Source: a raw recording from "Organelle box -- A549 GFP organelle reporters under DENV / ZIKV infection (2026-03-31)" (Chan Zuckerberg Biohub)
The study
Live A549 human lung adenocarcinoma cells, each well carrying one GFP-tagged organelle marker, were imaged in 3D every 6 h on a spinning-disk confocal in two uninfected wells, one Dengue-virus well and one Zika-virus well. With this marker there are 17 uninfected, 9 Dengue and 9 Zika fields; fields of one well may overlap and are not independent replicates.

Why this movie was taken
It is one uninfected control field (well B6) of that collection, for comparison with the infected wells; it was not chosen for any event. Left: GFP-tagged RAB11A, a marker for recycling endosomes, as a maximum projection that may not span the whole cell depth (gamma 0.7, fixed contrast, brightest parts can saturate). Right: label-free phase of the same field, one plane, reconstructed from brightfield. Only 4 frames, at 0, 6, 12 and 18 h after the first; filming began a few hours after virus was added to the infected wells. Scale 0.352 µm per pixel. Cells can move, divide or detach unseen between frames. Bleaching, drift and focus are uncorrected. Virtual-stain channels are not shown.

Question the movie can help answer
Without virus, how do the RAB11A signal and the cells' number, shape and arrangement compare across the four time points?

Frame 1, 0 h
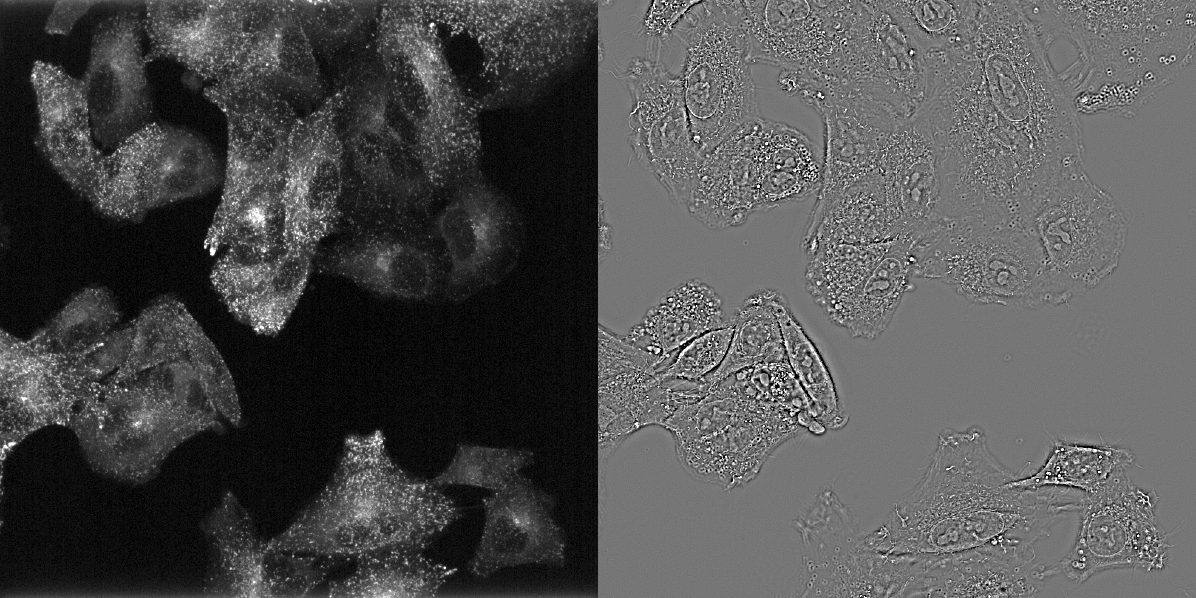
These A549 lung epithelial cells are constantly returning internalised membrane and receptors to their surface, and GFP-RAB11A marks the recycling endosomes that do it. From other work, GTP-bound RAB11A recruits effectors such as FIP proteins and myosin V. These carry vesicles between a compartment near the centrosome and the plasma membrane, supplying adhesion, migration and division. This uninfected field gives the baseline for that system over 18 h, against which Dengue or Zika effects can be judged.

At 0 h the cells are spread and subconfluent, growing as separate islands with bare substrate between them. Phase shows flattened cells with oval nuclei, clear nucleoli and granular cytoplasm, and no obvious rounded mitotic cell. RAB11A fills the cytoplasm with small puncta, and several cells also concentrate it in one bright patch beside the nucleus, probably the pericentrosomal recycling compartment. Nuclei are mostly dimmer, and the diffuse haze may be cytosolic RAB11A or unresolved vesicles. Some cells gather bright puncta at free edges and tips, as in the central island, which could reflect delivery to protrusions, though thickness also adds signal in a projection. Neighbours differ markedly in brightness, probably through unequal expression, so each cell is best compared with itself where it can be followed.

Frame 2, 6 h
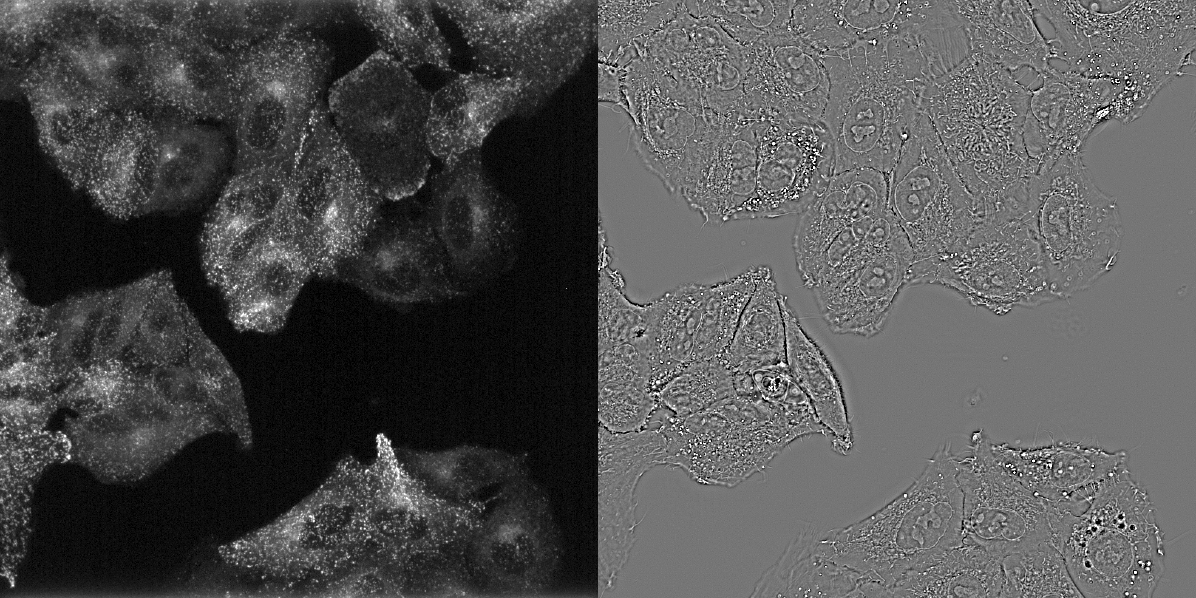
The epithelium is growing while its islands close up. In the lower island, one RAB11A-bright cell with a single long nucleus has been replaced by two equally bright cells with a nucleus each and a sharp border between them. It most likely divided between frames, although the left cell could be a neighbour that crawled in. The former broad protrusion now ends in two tips, one per cell, and the right-hand cell's tip is a narrow spike packed with RAB11A.

Next to the central island, a dim cell shows neither a nuclear outline in phase nor a clear nuclear shadow in RAB11A. Its cytoplasm radiates from one point, its RAB11A is diffuse apart from a faint central patch and a rim of puncta, and fibres span the gap where it has pulled back. It is probably entering or in mitosis, though flatter than a typical rounded cell. From other work, mitotic cells dismantle focal adhesions and leave such retraction fibres [PMC9106588].

The gap between the upper-left and central islands is largely filled, the left island has filled its notches, and a broad lamella has entered from the field's edge beside it. Elsewhere RAB11A remains in puncta and juxtanuclear patches, and puncta line one border in the central island. One lower-island cell has large dark-centred droplets of unknown identity, partly a matter of focus because it already held smaller bright ones. A vacuolated body inside the left island has become a compact sphere, perhaps a dying or engulfed cell.

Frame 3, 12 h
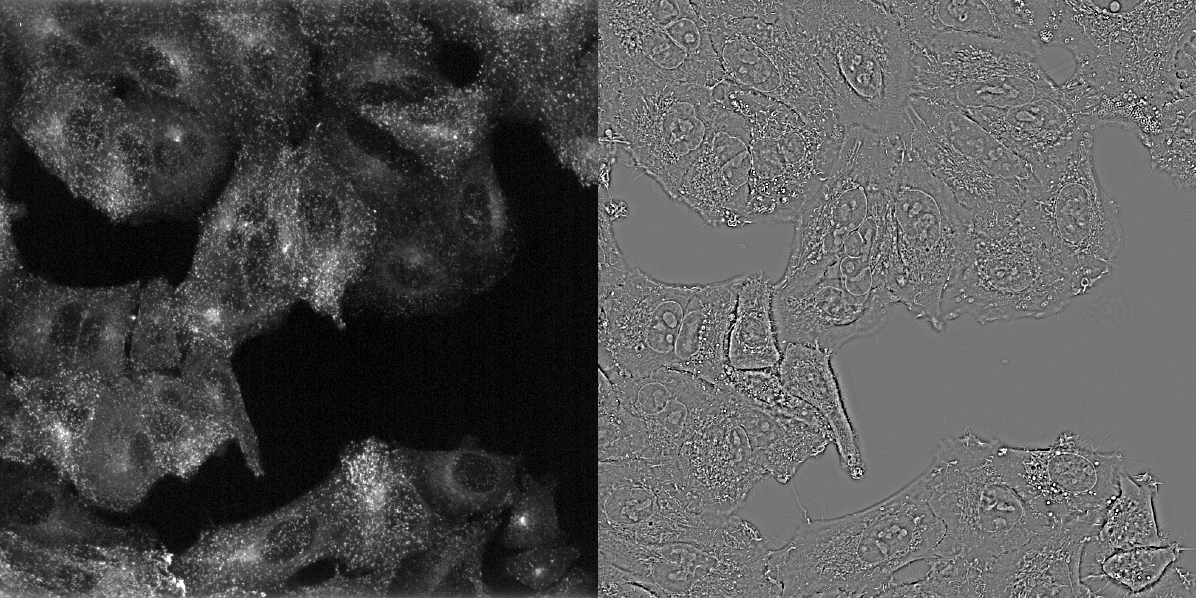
Division and movement are now merging the islands. Where the dim cell without a visible nucleus lay, two dim cells lie side by side along a straight border. Their elongated nuclei flank that border, and each has a hazy RAB11A patch on its far side. This mirror arrangement fits two daughters that have rebuilt nuclei and juxtanuclear recycling compartments, and supports mitosis in the previous frame.

Central-island cells have reached the left island, closing the channel between them with RAB11A-positive cytoplasm, and cells at the lower left now nearly join the left and lower islands. The left island's free-edge cell has a longer, thinner tail, its tip about 10 µm farther on, probably stretched under tension. Beside it, a compact cell is flanked by narrow slits with little RAB11A, suggesting locally pulled or loosened contacts.

Recycling endosomes remain punctate, and the dim upper-left cell keeps its single juxtanuclear spot. Average RAB11A brightness over cell-covered area is essentially unchanged. In the lower island the spike has been absorbed into a broad edge: the margin beside it moved forward 5 to 7 µm while its tip lost only a micrometre or two. The cell therefore spread around its spike more than it retracted, and RAB11A puncta stay dense behind that edge.

Where the droplet-filled cell lay, two small angular cells face each other, each with one bright RAB11A spot. They are probably its recent daughters, though contracted or newly arrived cells remain possible.

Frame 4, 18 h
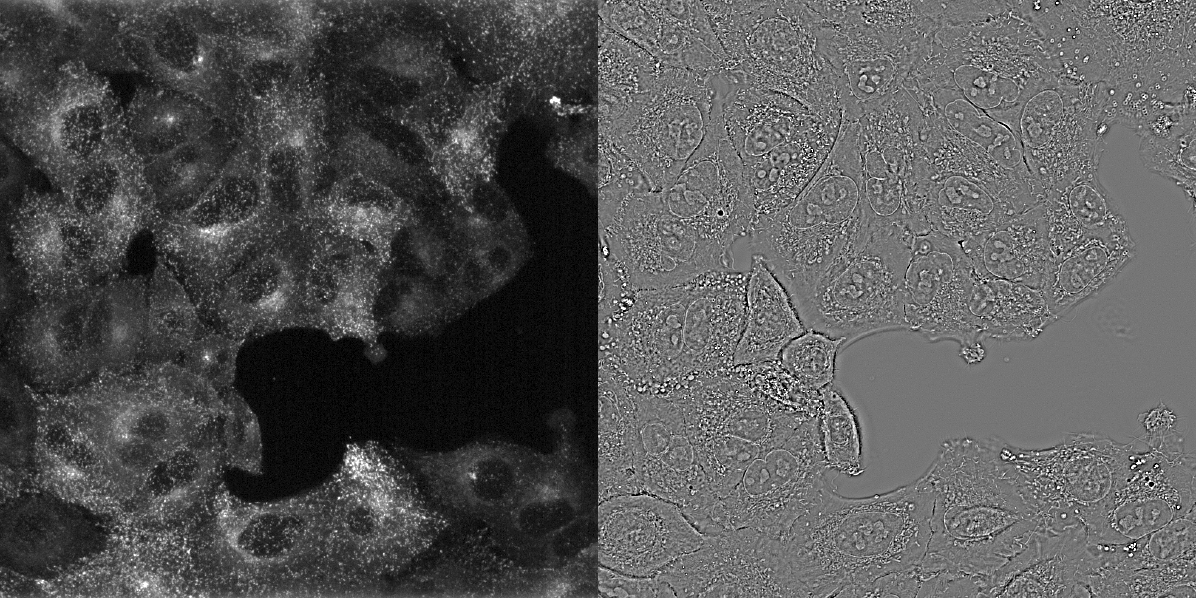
The separate islands have become a nearly continuous epithelial sheet. The large bay between the upper-left, left and central cells has shrunk to one small hole, and the left and lower islands now touch, leaving open substrate mainly toward the right. Cells cover about 84% of the field. More cells, not just wider ones, make this cover: at the right of the central island, two dim cells with one large nucleus each have given way to four smaller nuclei in two pairs, probably two divisions since 12 h. Migration and entry from outside add to it.

The long-tailed free-edge cell has been replaced by two small cells within its footprint, one compact with a bright RAB11A spot and one elongated. The elongated cell ends where the tail tip was, so division of the tailed cell is likelier than retraction, though an arriving neighbour is possible. The two angular cells of the lower island have given way to flat neighbouring cells, as expected if daughters respread. The dim upper-left cell, which had two nuclei and one RAB11A spot, now shows a thin RAB11A line between its nuclei and a patch beside each, so a border may have formed there.

The compact cell in the left island is now tapered and still within the sheet, so its slits did not lead to detachment. Recycling endosomes remain dispersed puncta, with crescents beside several nuclei and a persistent cluster at the lower island's edge. Two blebbed bodies at free edges could be dying cells or shed fragments, but losses look isolated. Without virus, shape and arrangement change far more than RAB11A organisation.

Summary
RAB11A recycling endosomes return internalised membrane and receptors to the cell surface. From other work, RAB11A and its effector FIP2 engage myosin Vb for this [PMC6328864], and the RAB11 effector RCP supports A549 motility [PMC5739595]. In these uninfected A549 cells, that system kept its layout while the epithelium multiplied and closed around it. At 0 h, spread cells formed separate islands, with RAB11A in scattered puncta and, in some cells, a juxtanuclear patch. By 6 h one lower-island cell had probably become two, and a dim cell near the central island had lost its visible nucleus and dispersed its RAB11A, probably in mitosis. By 12 h two cells with mirrored nuclei and RAB11A patches lay in its place, and the central cells had reached the left island. By 18 h most islands formed one sheet, with paired small nuclei at its right margin and two small cells in a tailed cell's footprint. Division, entry from outside and migration together drove closure. Recycling probably supplied membrane and adhesion receptors, but four snapshots cannot show the traffic itself.

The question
The movie answers this partly. RAB11A organisation is similar in all four frames: puncta throughout the cytoplasm, juxtanuclear patches in some cells and darker nuclei. The typical brightness of cell-covered area stays nearly constant, within about 5%, as in two other uninfected fields; the region of the brightest central cells dims as its cells move and change. Cell cover rises from about 59 to 64, 74 and 84% of the field. Visible nuclei, counted by eye, rise from about 25 to 38, roughly in step, so cells on average did not become much wider. Several likely divisions contribute, but entry into the field prevents a rate. Cells go from islands with protruding edges (0 and 6 h) to a packed, nearly continuous sheet (12 and 18 h). Only isolated blebbed bodies suggest loss. A few uninfected fields set no firm range for comparison with infection.

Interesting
In the lower island, RAB11A stays concentrated near one free edge at every time point. The protrusion there narrows to a spike as the cell probably divides, and the margin then spreads forward around it. This could be a lasting delivery site, inherited by one daughter, or crowding in thicker cytoplasm. Confidence is moderate for the pattern and low for the cause. Minute-scale imaging with a membrane marker, plus RAB11A or FIP knockdown, would test it.

The dim upper-left cell holds two nuclei and one RAB11A spot until 12 h, then shows a line between the nuclei and a patch beside each at 18 h. A binucleate cell may have divided, or a hidden border become visible. A similar close pair in the left island, present from 6 h, has a patch on each outer flank by 12 h, which favours two cells over one binucleate cell. Because FIP3 that cannot bind Rab11 raises the number of binucleate HeLa cells [PMC3310825], comparison with untagged cells is worthwhile. Confidence is low. DNA and membrane labels with frequent imaging would settle it.

Large droplets fill a lower-island cell at 6 h, and smaller bright ones lie in cells nearby at 18 h, perhaps its daughters. They could be lipid stores or swollen endosomes, and their contrast depends on focus. BODIPY and LysoTracker with continuous tracking would distinguish these.

